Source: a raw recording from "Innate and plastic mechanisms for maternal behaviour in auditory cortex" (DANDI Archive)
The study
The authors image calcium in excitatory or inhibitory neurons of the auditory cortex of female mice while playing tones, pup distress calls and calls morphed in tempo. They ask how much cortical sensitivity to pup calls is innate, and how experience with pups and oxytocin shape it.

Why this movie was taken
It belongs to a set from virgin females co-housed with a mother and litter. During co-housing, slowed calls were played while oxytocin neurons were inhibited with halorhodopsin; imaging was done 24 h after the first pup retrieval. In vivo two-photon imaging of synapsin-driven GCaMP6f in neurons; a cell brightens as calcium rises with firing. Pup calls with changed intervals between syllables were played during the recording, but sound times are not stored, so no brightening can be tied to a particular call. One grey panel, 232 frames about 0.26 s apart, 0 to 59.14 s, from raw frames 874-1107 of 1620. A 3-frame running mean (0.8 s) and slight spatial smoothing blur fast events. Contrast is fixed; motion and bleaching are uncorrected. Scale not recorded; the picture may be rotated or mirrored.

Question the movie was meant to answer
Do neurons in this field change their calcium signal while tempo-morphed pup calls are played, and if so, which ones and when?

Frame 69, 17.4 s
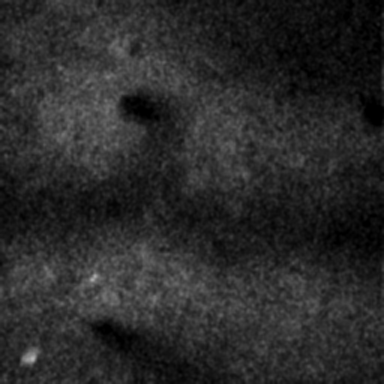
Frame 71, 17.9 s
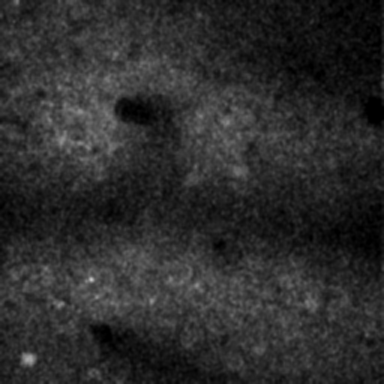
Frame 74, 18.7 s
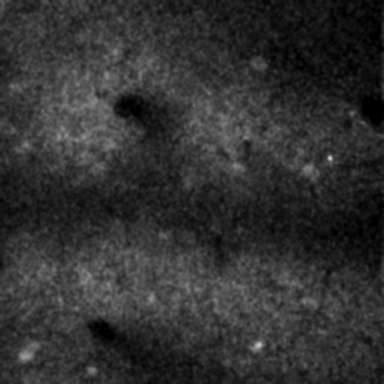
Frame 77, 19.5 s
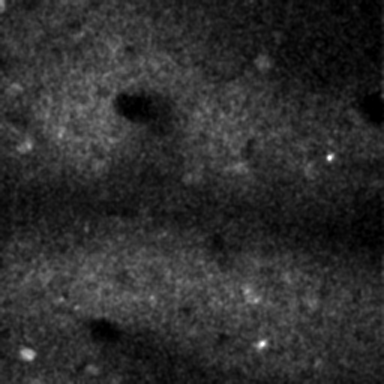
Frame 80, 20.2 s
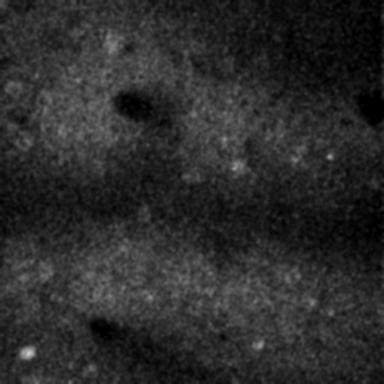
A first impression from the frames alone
A point lights about a second before each network crest, and another spot peaks after it. Seen: the compact point is distinct at 17.2-17.9 s, before the neuropil peak at 18.9 s. A point at nearly the same place relative to the lower vessel peaks at 42.0 s, before the crest near 43.3 s. The spot right of the lower vessel is bright later each time (about 19-19.5 s and 43-45 s), although in the second event it starts growing from about 41 s. Inference: an afferent bouton or early-recruited neurite could precede the population, giving a preserved activation order. The first instance lies within the lurch, so refocusing may mimic it.

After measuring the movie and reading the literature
Bright point does not reliably precede network crests
A tiny bright point in mouse auditory cortex peaked about a second before the two largest waves of activity in one clip, but before none of the four largest waves in two other recordings of the same tissue, so it is not shown to be a leader.

What could not be tested comes first. The full recording, unsmoothed frames, sound times and depth motion are unavailable, so neither the first reader's main check nor any cause can be settled.

The first reader saw a point of light near a blood vessel in mouse auditory cortex flash about a second before each of two waves of activity, and a larger spot peak later. Does one small neurite announce the network?

The place is real. After registration both flashes come from one position, where a faint punctum also shows in two more recordings of the same field. The flashes peak at 17.9 and 42.0 s, the field at 18.9 and 43.0 s, so the peak order holds for the clip's two strong crests. It does not hold for a weaker crest at 16.1 s, which no flash precedes.

Onsets are less tidy. In the first event the point half-rises 0.6-1.0 s before the main crest but two seconds after the field first began to rise. In the second it ties with the field under three of four definitions of 'field' and leads by 0.9 s under the fourth. The first flash starts during a lurch of up to 9.5 pixels, and no other frames move that far, so refocusing is not excluded there.

The key test is the same tissue at other times. The point led 0 of 4 strong crests in the two sister recordings, hence 2 of 6 in all, both in the clip where it was noticed. Three of those four negatives come during motion that also dimmed a static control punctum; only the one at 49.4 s is clean. One weak crest, at 54.8 s, does follow a flash by 2.1 s. Chance gives P = 0.026 for the chosen clip and 0.046 pooled, before correcting for choosing the point afterwards. Across all sites peaking in both events, order was not preserved: rho -0.33 over 66 sites, many probably noise.

The larger spot is high after 5 of 6 strong crests, but it also fires alone, and slow calcium decay alone would make its peak late (inference).

Averaging over three frames blurs onsets by about a frame; it could turn a small lead into a tie but could not create a one-second lead. Excerpting could: two coincidences in 59 s of a longer recording are what a selective look finds.

I therefore judge a preserved leader unsupported rather than disproved. Most likely this is an independently active small structure. Focus artefacts in boutons (PMC7318612) and movement-linked auditory activity (PMC10499203) are already known; the source paper could not be opened, and its abstract is silent on order.

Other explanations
1. Event 1 transient is partly or wholly refocusing, about 25%. For: it starts at the largest shift and poorest match, and no other frames are displaced as far, so my displaced-frame control (baseline 20.2 in other frames shifted more than 3 px) does not cover it. Against: it peaks as the match recovers. Axial motion unmeasured. This can be true together with the best explanation.
2. Loose recruitment near event onset without a fixed lead, about 20%. For: event 2 tie, P values above, 54.8 s crest. Against: 0 of 4 strong sister crests, one of them clean.
3. A true leader or afferent bouton announcing crests, about 6%. For: two peak leads of 1.0 s, a half-rise lead in event 1. Against: no lead on the 16.1 s crest, the clean 49.4 s negative, the event 2 tie under 3 of 4 definitions.
4. The larger spot holds a late place in a sequence, about 10%. For: high after 5 of 6 strong crests; in this clip it half-rises 0.3-0.7 s after the strip field. Against: it is absent after 50.9 and 16.1 s, fires at 14.1 s (rec_15981237) and 34.3 s (rec_15981236) without a strong crest, and slow somatic calcium decay delays a peak (established knowledge).

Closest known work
Nearest opened: PMC7318612 (passages): synaptic boutons in awake mouse visual cortex brighten or dim with axial shifts of a few microns. Same: small structure, brightness change during movement. Differs: visual cortex, presynaptic reporter, z measured.
PMC10499203 (passages): ongoing auditory cortex activity rises during locomotion. Same: movement-linked activity. Differs: locomotion measured; no activation order in the passages read.
PMC6664352 (passages): review of somatic, axonal and dendritic calcium signals; boutons can report afferent activity, but the underlying event is hard to infer from one compartment. Differs: no leader claim.
Not opened, abstract openings only: PMC3689151, repeating spike sequences in hippocampal CA3 ex vivo (millisecond scale, many cells); PMC8376248, stable ensembles in visual cortex (membership, not order).
Stereotyped cortical packet order is recalled from memory; a check did not return it, so it is a lead only. Nothing is left as demonstrably new here.

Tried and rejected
First registration script failed on a library argument, rewritten. The strict order test (19 sites, z>5.5) left one site, the larger spot, active in both events; it is insensitive because it drops the point in event 1 (z 3.5), so I reran it at lower thresholds that include the point. Cross-correlation of point with field: lags +1.0 s in the main movie (r 0.40, favouring the claim), -4.9 and -3.6 s in the sisters (r 0.31, 0.23), while the same measure finds the spot following the field in all 3 (r 0.48-0.73). At 2.5<z, 4 of 66 sites peaked 0.5-1.5 s before both crests; at z>3, 1 of 9; no chance rate was computed for this. Brain-motion speed against field signal at zero lag: r 0.43, 0.76, 0.12, so a movement link is suggested in 2 of 3 movies, and brightness change from depth motion itself is not excluded. Other-subject movies were not opened: the same structure cannot be found in them.

